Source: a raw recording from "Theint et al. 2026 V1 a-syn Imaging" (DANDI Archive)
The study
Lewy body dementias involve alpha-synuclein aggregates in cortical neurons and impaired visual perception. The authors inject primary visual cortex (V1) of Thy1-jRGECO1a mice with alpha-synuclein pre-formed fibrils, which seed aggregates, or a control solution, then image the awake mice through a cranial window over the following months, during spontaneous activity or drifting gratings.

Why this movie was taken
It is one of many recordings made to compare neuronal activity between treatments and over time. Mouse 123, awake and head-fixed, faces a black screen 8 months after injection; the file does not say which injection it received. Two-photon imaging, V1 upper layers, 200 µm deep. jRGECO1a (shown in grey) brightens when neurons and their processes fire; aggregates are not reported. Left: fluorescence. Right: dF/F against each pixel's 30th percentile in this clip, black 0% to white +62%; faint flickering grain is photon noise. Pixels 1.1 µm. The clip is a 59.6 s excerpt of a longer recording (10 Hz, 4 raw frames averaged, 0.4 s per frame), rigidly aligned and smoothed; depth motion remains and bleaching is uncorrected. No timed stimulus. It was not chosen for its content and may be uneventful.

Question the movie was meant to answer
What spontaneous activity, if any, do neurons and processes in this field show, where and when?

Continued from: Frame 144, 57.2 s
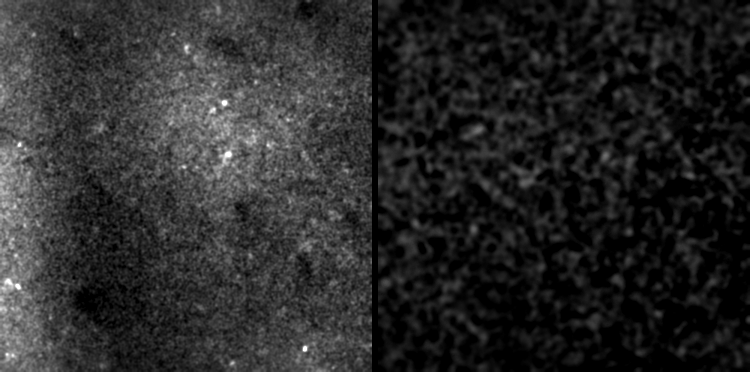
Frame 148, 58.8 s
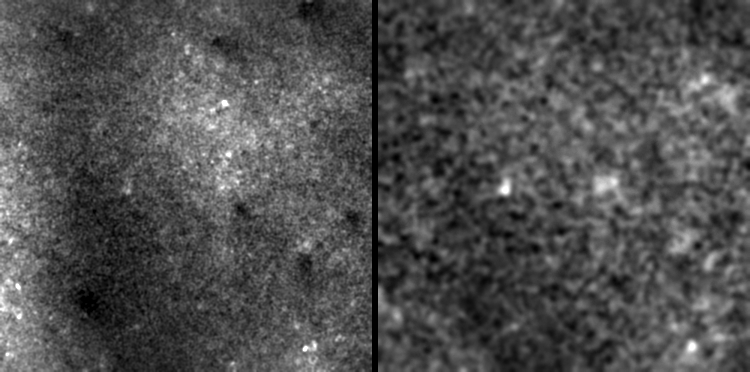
Layer 2/3 falls quiet, then brightens across the whole field by 58.8 s, most simply through synchronous calcium entry into dendrites and axons. The neuropil is about 3% below baseline at 57.6 and 58.0 s, recovers partly at 58.4 s and reaches 19% above baseline in the next frame, most strongly on the right. Shared, perhaps arousal-linked, input would act this fast. One dark profile at the upper right corner sharpens and one bright central punctum dims, so a small shift may contribute, but the other dark profiles keep their outline.

A small soma or process left of centre jumps from nothing to about 45% above its surroundings at 58.8 s, as a burst of spikes could produce, and a weaker cluster gains below the central puncta. Sites at lower right and upper right also rise, starting at 58.4 s. Each lies roughly 15 µm from the ring and the outer upper-right site that were bright at 48.4 s, so these are different cells or processes rather than the same ones coming back. A single recurring focal plane therefore does not explain them; different members of the local network taking part in successive active states could.

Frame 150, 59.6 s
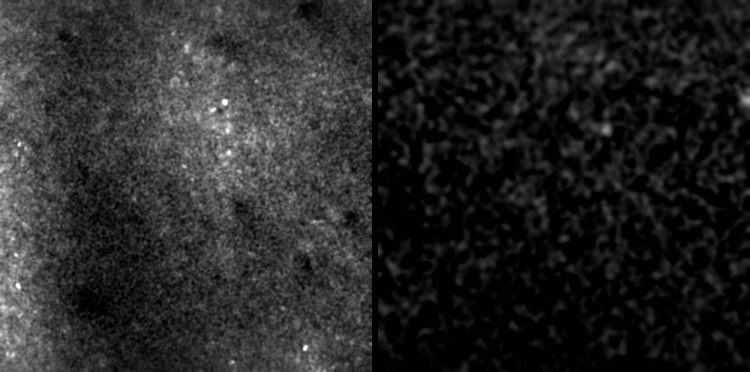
Layer 2/3 ends the clip by losing its broad brightening again, as when shared input stops and calcium clears. The neuropil more than halves by 59.2 s, with the upper field sinking least, and is back near baseline by 59.6 s. The unlabelled dark profiles at lower left and below the centre keep their sharpness, so the fall does not require a different plane. A thin process near the right edge and a punctum between the central puncta do become clearer at 59.6 s, so a small shift is possible.

The left-of-centre site keeps about a third of its local signal at 59.2 s and a tenth at 59.6 s, a graded loss that suits jRGECO1a in these mice and supports a brief burst. The central cluster and the upper-right site hold their smaller local signals at 59.2 s, when the neuropil has already dropped, and lose them by 59.6 s. The lower-right site fades over the same frames while its neighbouring punctum holds. At 59.6 s the new central punctum and a right-edge site exceed the quiet neuropil; either brief firing or refocusing could explain those. No second, calcium-insensitive signal was recorded, so motion cannot be wholly excluded for any one site.

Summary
Layer 2/3 neurons admit calcium when they spike or receive strong input; jRGECO1a brightens, then dims within a few tenths of a second as calcium is cleared. Here the neuropil swung repeatedly between dim states, 4 to 8% below baseline, and brief field-wide brightenings of 12 to 19%, near 2.4, 8.4, 11.2, 14.8, 17.6, 24.8, 27.2, 30.0, 35.2, 38.4 to 40.4, 42.4, 48.4, 53.2 and 58.8 s. Shared input to dendrites and axons, perhaps arousal-linked, is the likeliest cause. Unlabelled dark profiles kept their place and outline, and the typical bright punctum changed little, while the surrounding neuropil changed by about a fifth; depth motion may add to the swings but need not drive them. Soma-sized sites, some ring-shaped and about 10 µm wide, brightened by 40 to 70% over their surroundings, for example at 14.4, 23.2, 24.8, 34.0, 38.8, 48.4, 49.6 and 55.2 s. Most then kept about a fifth to four-fifths of that signal 0.4 s later and a quarter or less after 0.8 s, in line with the fast decay measured in Thy1-jRGECO1a mice (PMC6181368).

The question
The movie shows sparse spontaneous activity in single cells and probably synchronous activity in the neuropil. The best cellular evidence is the central ring-shaped soma (14.0 to 15.2 s), the right-edge sites (24.0 to 25.6 and 49.6 to 50.0 s), the upper-centre soma (30.4 to 37.6 s, strongest over dim neuropil at 34.0 and 37.6 s), the soma below the centre (38.4 to 39.6 s) and the soma left of the central pair (44.0 and 48.0 to 48.8 s). Local signals were far more frequent in the brightest fifth of frames than in the dimmest, about 2.9 against 0.3 per frame, so cells tended to join the active states. Some motion in depth remains, notably around the 11.2 s event and in a slow change at an upper-central structure, and no calcium-insensitive signal was recorded, so single sites are strong candidates rather than proof. Nothing here identifies the injection or shows an effect of aggregates.

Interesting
First, some puncta, notably one central and one lower-right, stay bright from 0.0 to 59.6 s. They could be lysosomal jRGECO1a, known from other work (PMC4846379), or lipofuscin in this ageing tissue. Their persistence is clear, their identity a guess, and both are too bright for this display to show whether they also respond. Emission spectra, and LAMP1 staining of the same tissue, would test it.

Second, different cells take part in successive active states. The outer upper-right site is bright at 9.2, 27.2, 35.6, 42.4, 44.0 and 48.4 s, but neighbours about 15 µm away, not the same cells, brighten at 58.8 s. A shifting group sharing input is my reading, with moderate confidence. A calcium-insensitive second fluorophore or fast volumetric imaging, with pupil and running recorded, would test it.

Third, few cell bodies stand out in any one frame, yet averaging the clip reveals many dim rings of soma size. Low resting calcium, low expression and photon noise probably hide them, so sparse visibility is not evidence of cell loss. Layer 5 expression is usually higher in these mice (PMC6181368), so layer 5 apical dendrites may contribute much of the neuropil signal. A depth stack, visual stimulation and NeuN counts would help.

